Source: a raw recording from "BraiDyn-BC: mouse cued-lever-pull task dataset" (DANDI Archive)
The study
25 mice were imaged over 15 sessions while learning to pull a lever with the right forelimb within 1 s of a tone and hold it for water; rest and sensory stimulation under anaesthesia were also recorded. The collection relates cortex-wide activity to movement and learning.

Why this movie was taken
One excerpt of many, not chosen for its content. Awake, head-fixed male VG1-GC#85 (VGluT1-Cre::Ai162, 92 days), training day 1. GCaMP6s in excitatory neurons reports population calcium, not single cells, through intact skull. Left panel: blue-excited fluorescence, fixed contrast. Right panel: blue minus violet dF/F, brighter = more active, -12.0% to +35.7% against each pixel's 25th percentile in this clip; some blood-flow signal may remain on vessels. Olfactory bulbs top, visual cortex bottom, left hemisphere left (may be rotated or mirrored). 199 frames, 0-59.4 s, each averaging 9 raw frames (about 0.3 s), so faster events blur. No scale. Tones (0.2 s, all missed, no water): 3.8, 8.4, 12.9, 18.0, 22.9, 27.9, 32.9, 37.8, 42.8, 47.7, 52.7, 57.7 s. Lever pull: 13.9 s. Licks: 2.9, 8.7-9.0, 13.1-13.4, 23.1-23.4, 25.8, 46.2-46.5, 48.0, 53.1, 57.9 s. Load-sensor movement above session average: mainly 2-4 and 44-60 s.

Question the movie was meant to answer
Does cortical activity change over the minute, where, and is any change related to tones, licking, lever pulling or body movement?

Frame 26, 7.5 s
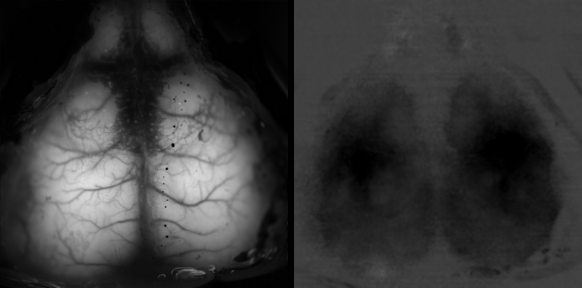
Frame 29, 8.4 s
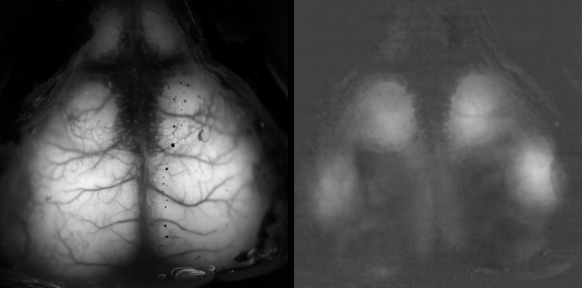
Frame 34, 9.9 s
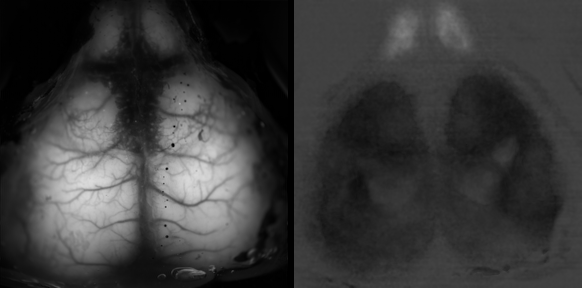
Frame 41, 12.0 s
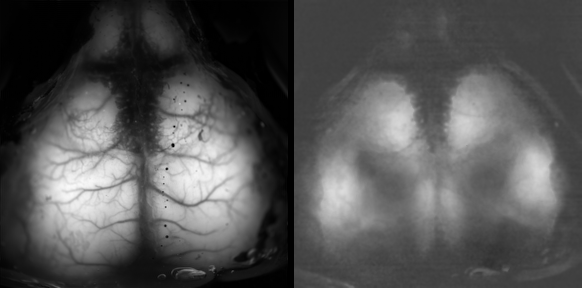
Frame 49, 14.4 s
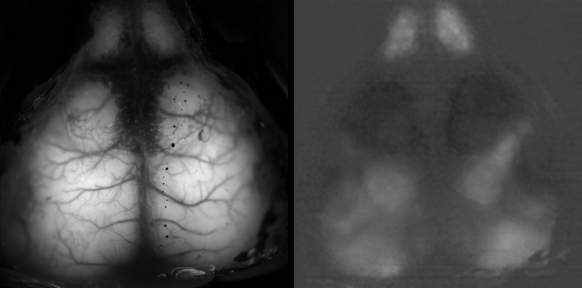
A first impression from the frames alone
Paired frontal-lateral bursts repeat at a similar interval of about 1 s. Seen across the notes: ignitions at 6.6 then 7.8 s, 10.8 then about 12.0 s, and 15.9 then about 16.8-17.1 s, so the gap is close to 0.9-1.2 s each time, at 0.3 s resolution. In the last two pairs the second burst is larger or wider and adds retrosplenial strips. Inference: this may be a slow cortical or thalamocortical rhythm emerging in low-arousal wakefulness, with excitability building between cycles, rather than unrelated bursts. Only three pairs are visible, so chance or paced facial movement remains possible.

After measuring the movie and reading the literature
Frontal-lateral cortex bursts often about 1 s apart
In one minute from one awake mouse, the front and outer sides of both brain hemispheres repeatedly light up together, and 9 of 23 gaps between these bursts last about a second, more than random timing gives, but the gaps vary too much to show a steady rhythm and the cause could not be tested.

No steady rhythm is shown, and its cause cannot be tested here: that needs face video, pupil and full-rate frames over the session. Gaps between bursts run 0.6-7.5 s (CV 0.72) and the rises show no autocorrelation at 0.9-1.2 s (p 0.21). That test finds 92% of synthetic pair trains but only 37% of imperfect rhythms.

What is seen is solid. Frontal and lateral cortex of both hemispheres ignite together; all six listed ignitions are there, as jumps of 9-20% dF/F in a frame, visible in blue light alone and without image shift. Of 24 onsets, 21 resemble one template map at r 0.6 or more and 12 at 0.8 or more. In the same mouse the next day 13 of 19 reach 0.8; in the anaesthetised clip 3 of 14, and in three other mice 2 of 15, 1 of 11 and 0 of 9. So the map belongs to this mouse as far as counted.

The reader's gaps are right: 1.2, 0.9 and 1.2 s. They are also commoner than expected: 9 of 23 gaps fall at 0.9-1.2 s, against 20% for random bursts passed through calcium decay and 0.3 s averaging (p 0.007), or 21% with a 0.6 s refractory time (p 0.012). Outside the reader's pairs it is 6 of 15 (p 0.006-0.014). Averaging and burst width therefore do not readily produce it; an earlier dead-time test that suggested so had almost no power. Against this, the frontal trace alone shows little (3 of 13, p 0.19-0.29), tests were not corrected for multiplicity, gaps are quantised to 0.3 s, and 0 of 5 other movies show the excess, though with 45% power. One minute of one mouse cannot settle it.

Growth from first to second burst holds in 2 of 3 pairs, with retrosplenial strips; in the first pair the second burst is smaller.

Events are not locked to tones (p 0.63) or licks (5 of 24 against 4.8 expected), nor clearly tied to stillness (17 of 24 onsets, 14.4 expected), though mean level is higher when movement is low (p 0.019). Whisker movement, internal state and interictal-like events (none according to the authors) stay open.

Bilateral barrel-motor motifs (PMC5328594) and slow fluctuations in quiet wakefulness are in print. What is left as new is the short-gap preference in one clip.

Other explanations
(1) Whisking, sniffing or jaw movements driving or pacing events: about 45%, compatible with the best explanation. FOR: frontal plus lateral somatosensory map. AGAINST: 5 of 24 onsets lie within 0.6 s of a lick, 4.8 expected by chance; no lever event near the six. Whisking untestable here.
(2) Slow cortical or thalamocortical rhythm with build-up: about 15%. FOR: short-gap excess survives realistic averaging; wider second burst in 2 of 3 pairs. AGAINST: CV 0.72, autocorrelation p 0.21 (weak test for an imperfect rhythm), 1 of 3 pairs reversed.
(3) Interictal-like events of GCaMP6 lines (PMC5604087): about 12%. FOR: frontal-lateral, bilateral, over 10% dF/F, 24 onsets per minute (0.4 Hz), reported refractory 0.5-1 s; the 6.6 s flash has FWHM 0.42 s, day-2 ones 0.55-0.59 s. AGAINST: most frontal events last 0.7-5 s, and the dataset authors report none.
(4) Averaging or detection dead time creating the gap excess: about 5%, for the excess only.
(5) Illumination, motion or subtraction artefact: under 3%.
(6) Tone locking: p 0.63; under 5%.

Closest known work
Nearest, opened in passages: PMC5328594, wide-field GCaMP with single-unit recording; barrel-cortex spikes link to bilateral barrel + motor motifs in spontaneous activity. Same map; what is left as new is the excess of 0.9-1.2 s gaps, in one clip.
PMC6331430 (opened, passages; review): low-frequency fluctuations in quiet wakefulness, interareal coherence with a delta (1-4 Hz) peak, possible link to respiration. Similar time scale; mostly Vm/LFP.
PMC8253780 (opened, passages): the two barrel cortices correlate more in quiet wakefulness than in whisking. Same bilateral synchrony; no frontal map or gap statistic in the passages read.
PMC5604087 (opened, passages): aberrant events in GCaMP6 lines, frontal-lateral, symmetric, 0.5-1 s refractory. Similar place and time scale; Ai162 not in its Table 2.
PMC6608481 (Vanni & Murphy 2014): not opened; title seen in the source reference list.

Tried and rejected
WITHDRAWN from my first version: that detector dead time explains the gap excess. The dead-time exponential test behind it (p 0.06-0.20 whole clip) found only 1-2% of synthetic pair trains, so its negatives mean little. The 99% power in a check was for the AR test on easy synthetic trains; on realistic ones it is 45%. Also withdrawn: same map in #127 at 56.4 s by eye; its onset at 56.1 s matches at r 0.44. Also narrowed: the tie to low movement.
REJECTED: motion, illumination, subtraction artefact; tone locking; lick locking; short-long alternation, not robust over thresholds. A ragged raised spectrum at 0.7-1.0 Hz was not tested against surrogates.
Some matched simulations kept under 30 runs and give no p. The first positive control crashed. Ten literature searches.

